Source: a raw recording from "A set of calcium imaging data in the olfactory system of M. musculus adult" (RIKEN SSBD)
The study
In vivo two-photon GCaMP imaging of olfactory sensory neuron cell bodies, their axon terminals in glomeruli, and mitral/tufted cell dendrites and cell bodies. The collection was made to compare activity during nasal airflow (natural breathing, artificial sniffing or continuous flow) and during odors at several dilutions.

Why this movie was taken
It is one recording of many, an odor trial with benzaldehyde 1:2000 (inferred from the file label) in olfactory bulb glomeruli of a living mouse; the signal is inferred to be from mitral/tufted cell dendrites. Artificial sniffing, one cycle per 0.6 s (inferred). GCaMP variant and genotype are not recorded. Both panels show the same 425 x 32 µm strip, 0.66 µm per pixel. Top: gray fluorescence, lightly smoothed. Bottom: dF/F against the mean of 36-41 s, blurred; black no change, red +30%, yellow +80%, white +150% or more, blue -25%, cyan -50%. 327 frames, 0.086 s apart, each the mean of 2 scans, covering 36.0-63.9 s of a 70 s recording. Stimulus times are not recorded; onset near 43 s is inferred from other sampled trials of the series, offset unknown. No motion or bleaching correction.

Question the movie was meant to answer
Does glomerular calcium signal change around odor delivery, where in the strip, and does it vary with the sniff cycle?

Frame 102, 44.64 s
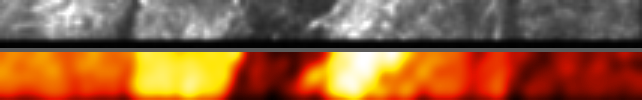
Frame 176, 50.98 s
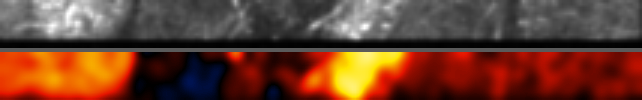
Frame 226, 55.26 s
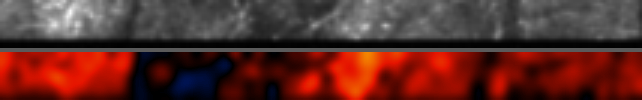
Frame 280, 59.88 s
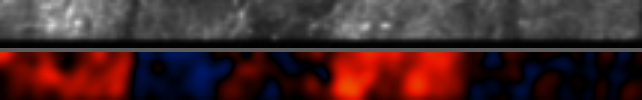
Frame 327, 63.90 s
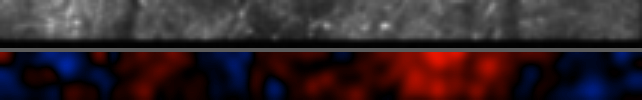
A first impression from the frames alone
Sniff phase moves further at offset and does not return for at least 8 s. Seen: near 55.5-56 s the end glomerulus and mid-strip peak a further 0.15-0.2 s earlier within a few cycles, and the opposite end barely moves. At 63.4-63.9 s the end glomerulus has its pre-odor swing size (about +7% to -11%) but is nearly half a cycle off, so its trough coincides with the opposite end's peak. Amplitude has recovered and timing has not. Inference: a lasting after-effect holds the drive in a new phase, for example an adapted mechanical response that unmasks another component, odor released from mucus on exhalation, or altered inhibition. Desorption during the opposite flow direction would predict such an antiphase drive.

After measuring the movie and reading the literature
Sniff rhythm flips after an odor ends
In one recording, after benzaldehyde apparently ended, one glomerulus-like area of a mouse's smell center kept pulsing with each sniff about as strongly as before the odor but upside down, in 13 of 13 sniffs over about 8 seconds, while an area at the other end of the strip kept close to its normal timing; the cause is untested.

First, what could not be tested: there is one odor trial, no airflow or odor-sensor trace, and no recording of sensory input, so the cause is open and offset is inferred.

Each artificial sniff makes parts of this strip brighten and dim. Before odor, the left-end region and the right end do so nearly together, peaking at 61 and 77 ms of the 600 ms cycle. During benzaldehyde the left region doubles its swing and peaks at 505 ms.

At 55.5-56 s the left region passes through a small-swing cycle and settles at 347 ms; the bright mid-strip goes from 543 to 326 ms, and the right end moves by 11 ms. From then to 63.5 s, the left region is 263-299 ms from its pre-odor phase in 13 of 13 cycles, against 0 of 11 before odor; the mid-strip is displaced in 13 of 13 and the right end in 0 of 13. The left swing is 10.5%, against 10.3% before, and initially mirrors the old waveform (r -0.98, about four cycles; later about -0.84).

Two other odor-driven areas, the second left area and a narrow edge, do not show it (0 and 1 of 13, weak swings). So it belongs to two of the four odor-driven regions examined.

Averaging, blur and the fixed sampling phase apply to the whole strip and to both movies, so they could not flip one region alone. Motion at the sniff rhythm is under 0.1 px and both panels agree. A slow focus change cannot be excluded, since lateral drift reverses near 55 s. The airflow-step movie of the same strip changes at about the same time and shows no flip (0 of 13). The first reader's flow-step refutation therefore failed in the one control available; the airflow-record test remains open.

Leftover odor, flushed by clean sniffs and rebuilding between them, fits the shared new phase, the second brightening and the mid-strip fade with its mean (r 0.72). Against it, the left swing stays flat while its mean falls from +43 to -2%, and the second left area does not join. A true inversion of the airflow response fits the left region but not the mid-strip, which had little airflow response to invert. I give leftover odor 35%, neural inversion 22%, changed flow 20%, and incomplete or rerouted odor 15%. Reversed-flow desorption has no direct support.

The nearest paper opened, PMC7378796, reports sniff locking without odor and phase advance during odor. What is left as new is the half-cycle difference lasting about 8 s after odor. The likely source paper and an 'odor afterimage' paper could not be read, so priority is uncertain.

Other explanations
1. Neural sign inversion (inhibition, or an odor-altered mechanical response, at the sniff phase that used to excite). About 22%.
- For: mirror-image L waveform, swing independent of mean.
- Against: mid-strip swings about 8% in the same new phase from only 2.7% before (gain -2.9), more than its old airflow response; the phase drifts; no inhibition measured.

2. Odor-specific change in flow or valve timing at offset. About 20%.
- For: no airflow trace; L and R both move about 30 ms near 58.5 s; rebrightening lasts about 2 s.
- Against: R keeps rhythm and near phase; the flow movie keeps L's phase.

3. Odor not fully off, or arriving by another route or concentration. About 15%. Offset is inferred, though the flow movie switches at a similar time.

4. Slow focus change, motion, bleed-through, sampling or display. About 4%. Lateral drift reverses near 55 s, but drift cannot readily invert a sniff-locked signal.

5. Indicator saturation or slow calcium decay. About 2%; a first-order lag cannot invert the signal at baseline mean.

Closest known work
NEAREST OPENED: PMC7378796 (passages). Same: sniff-locked glomerular and mitral/tufted calcium without odor, attributed partly to mechanosensation, and odor-evoked phase advance of mitral cells. Left as new: a half-cycle phase difference lasting about 8 s after odor; not in the passages read.

PMC8059884 (passages): diverse inhalation-linked glutamate drive, some slow to return after offset; suppression mostly inherited from input. No post-offset inversion in passages read.

PMC3578271 (passages): odor-offset calcium increases in juxtaglomerular neurons. Not a sniff-phase change.

PMC3626767 (passages): retronasal glomerular input is smaller, slower and slower to recover, and might be identified by exhalation timing. Retronasal delivery, not an after-effect.

PMC3027679 (passages): airflow-driven respiratory patterning. PMC4672005 (passages): adaptation changes response timing.

NOT OPENABLE: PMC3761593, titled in a reference list as a persisting 'odor afterimage', the strongest unread lead; PMC4299258, receptor mechanosensitivity.

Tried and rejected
- Sniff-clock slip: R stays at 0.600 s, 0 of 13 cycles flipped.
- Sniff-locked motion: at most 0.08 px in every window.
- Display artefact: gray and colour panels agree.
- Mixed regions inside L: four quadrants and 7 of 7 column bins agree.
- General after-effect of the companion flow step: 0 of 13 cycles.
- Unchanged airflow drive plus decaying odor: needs a 20% component that does not decay.
- My earlier statement that all strongly odor-driven areas shift: withdrawn, G2 and the edge do not.

NOT RUN, because the data do not exist here: repeat odor trials, another odor, a clean-air valve switch, airflow and odor-sensor traces, receptor-terminal imaging of the same glomerulus, the period after 63.9 s.

